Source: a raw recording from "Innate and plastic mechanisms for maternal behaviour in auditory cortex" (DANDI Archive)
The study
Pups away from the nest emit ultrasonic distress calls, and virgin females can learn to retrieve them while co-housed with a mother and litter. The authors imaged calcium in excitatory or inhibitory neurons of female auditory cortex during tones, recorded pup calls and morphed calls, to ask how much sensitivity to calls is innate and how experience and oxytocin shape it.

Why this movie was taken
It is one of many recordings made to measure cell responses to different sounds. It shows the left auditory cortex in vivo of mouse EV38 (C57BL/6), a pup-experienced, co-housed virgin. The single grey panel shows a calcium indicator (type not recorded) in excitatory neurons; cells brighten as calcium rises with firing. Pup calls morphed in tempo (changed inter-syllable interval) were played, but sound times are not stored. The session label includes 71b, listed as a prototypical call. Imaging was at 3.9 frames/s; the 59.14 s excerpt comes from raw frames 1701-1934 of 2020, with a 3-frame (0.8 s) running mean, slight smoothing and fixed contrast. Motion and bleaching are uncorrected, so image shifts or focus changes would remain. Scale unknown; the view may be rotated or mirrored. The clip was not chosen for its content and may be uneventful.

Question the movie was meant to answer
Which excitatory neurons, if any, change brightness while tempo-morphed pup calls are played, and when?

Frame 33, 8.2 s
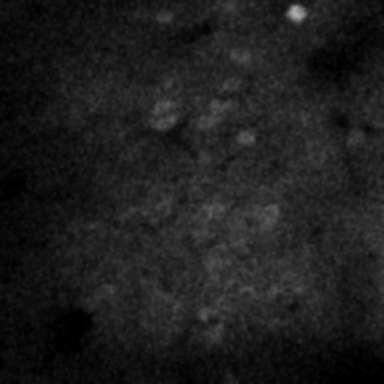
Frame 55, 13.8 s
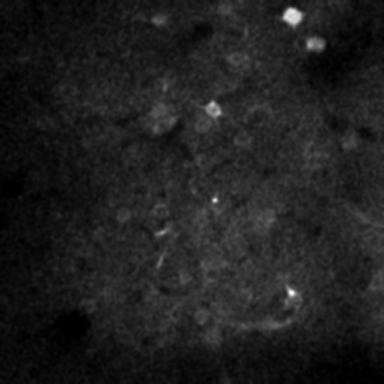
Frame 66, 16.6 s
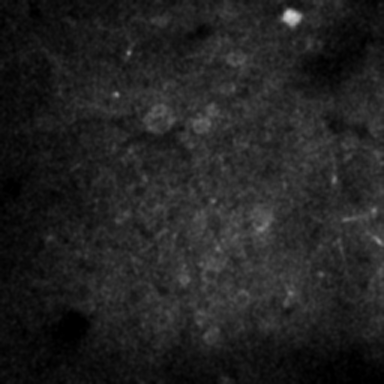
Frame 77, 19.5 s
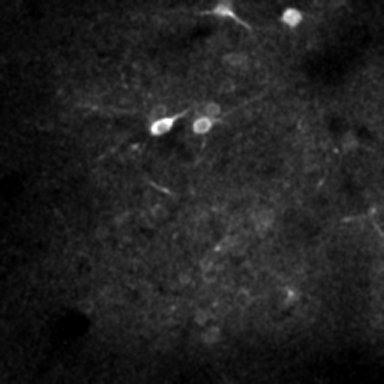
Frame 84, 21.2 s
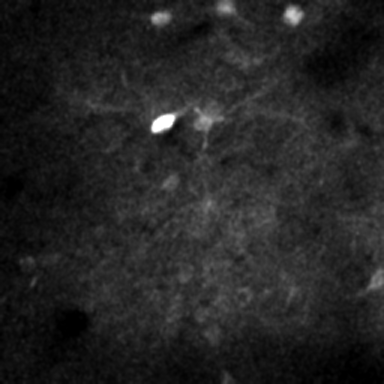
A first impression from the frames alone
Two fixed neurite points flash about every 10 s with a neuropil brightening. Seen: the same two points light together near 5.9, 16.5, 25.9, 36.5, 46.3 and 57 s, with a slight neuropil rise. They stay dark between events even when the tissue lies in the same position. The lower point outlasts the upper at least near 27 and 58 s. The intervals look alternately long and short (about 10.6, 9.4, 10.6, 9.8, 10.7 s), although the 0.8 s running mean makes that uncertain. No soma repeats on the same schedule. Inference: these may be boutons or dendrite cross-sections driven by a paced input. A repeated sound could pace them, and unequal stimulus lengths could give unequal intervals. A slow internal rhythm or periodic movement of the animal is also possible. If sound is the cause, these fine processes would be the most reliable responders in the field.

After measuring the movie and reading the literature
Tiny neurites flash on a ten-second schedule
In one recording of a mouse's hearing cortex, two pinpoint nerve-cell processes and about seven other small spots brightened on a shared 10-second schedule through six cycles, matching the sound-trial spacing that the recording length implies; the sound times themselves are not stored, so the cause is untested.

The cause cannot be tested here: there are no sound times, silent recording or animal video, and a search for a shared trial phase in five other movies was negative. What follows separates what is seen from that.

Seen: two pinpoint structures above the left-hand pair each flash at 6 of 6 cycles in 59 s, reaching 29-74 grey levels against at most 13 more than 2 s away from events. They stay dark in off-event frames with similar image position or a similarly low focus proxy, and image displacement before events is ordinary. They are not alone. A matched filter finds nine separate clusters on the 40-frame rhythm, essentially at one phase, and none at six clearly different periods. Only three of ten inspected sites are strong at all six cycles. Thin correlated lines join some spots, suggesting dendrite or axon branches; how many cells they belong to is unknown. Neuropil is highest at exactly these times, though its biggest peak is off schedule.

Weaker parts of the first reading: alternating intervals rest on five values blurred by a 0.8 s mean; near 27 s the lower point outlasts the upper only in a faint tail. None of 19 cell bodies followed the schedule, but a planted 60-level signal was caught in only 11 of 19 and a 20-level one in none, so a modest somatic response could be missed. 'Most reliable responders' therefore means only the strongest repeaters visible in this clip.

Inferred pacing: all six frame totals in the record are 20 plus a multiple of 40. Forty frames is 10.24 s; the upper point's fitted period is 10.17 s, scattering 0.19 s on an exact grid, the lower 0.48 s. Fifty trials would suit five morphs ten times each. This makes one response per trial the likeliest reading, about 75%, including a minority share for sound-evoked arousal, which can drive cortex. A slow internal rhythm remains possible.

Elsewhere: 0 of 5 other movies shows the pattern, although moderate planted signals were mostly recovered and weak ones mostly missed. They are other fields, including a different EV38 field, so the same structures were never retested.

Averaging and smoothing could lengthen pulses and blur lags but not make this rhythm; the 234-frame excerpt could be a lucky stretch. Sound-evoked calcium in auditory-cortex dendrites, with branches mostly acting together, is known (PMC9233502); boutons too. The source paper could not be read. Most likely an ordinary trial-locked neurite response, useful as a hint to the trial clock.

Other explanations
1. Sound-evoked arousal or movement on the same schedule, about 25%. For: PMC9905016 (opened): sounds evoke stereotyped movements that predict visual-cortex activity; neuropil rises too. Against: no extra image displacement before events, which does not exclude whisker or pupil changes.
2. Internal rhythm near 0.1 Hz, about 15%. For: period in the slow-rhythm range (general knowledge), lower-point jitter, no common phase in other movies. Against: pulses on a flat baseline, off-schedule neuropil peaks, match to implied trial length.
3. Motion or focus, about 2%. For: focus proxy low at events 1, 3, 5. Against: off frames with equal position or focus proxy stay dark; correlation of the upper point with focus proxy -0.18 and displacement 0.16.
4. Laser, scan, averaging or display artefact, about 1%. A 3-frame running mean, 0.9 px smoothing, gamma and 1.5x enlargement cannot create a 40-frame rhythm in nine separate spots; they do lengthen pulses and blur lags. Excerpting could: 234 of 2020 frames may be a lucky stretch, untestable here.
5. Chance rhythm picked by eye, about 3%. Against: 9 clusters at 40 frames, 0 at 34, 36, 38, 42, 44, 46. The correlated clusters may come from few cells.

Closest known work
Nearest opened: PMC9233502 (passages): sound-evoked calcium in layer 2/3 tuft dendrites of mouse auditory cortex; about 18-20% respond; branches of one neuron act alike, occasionally only one. Same: correlated but not identical fine processes. Differs: anaesthetised, tones, fear conditioning, known sound times. What is left as new: only an instance during pup-call playback in a co-housed virgin, with cause untested.
PMC5928246 (passages): sound-evoked dendritic transients and single-spine transients, auditory cortex; differs: single labelled neuron, noise bursts.
PMC5614559 (passages): tone responses of thalamocortical boutons; differs: thalamic labelling.
PMC9905016 (passages): movement explains sound-evoked visual-cortex activity; the arousal rival.
PMC8387235 (passages): pup-call responses in co-housed virgins by units and photometry; no neurites.
PMC6974354 (not opened, abstract): tuft and soma tightly coupled in visual cortex.

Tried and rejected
Motion, focus and movement before events. Chance periodicity. Common trial phase across movies: not found in 5 of 5; other4 has 6 of 19 r>0.5 positions at the main phase but 12 at another; neuropil of other5 also has a local peak at 40 frames, at a different phase. First weakest-cycle test failed its planted control (at most 21 of 60) and was replaced. Strict alternation: not supported. Soma on schedule: 0 of 19, but control weak.

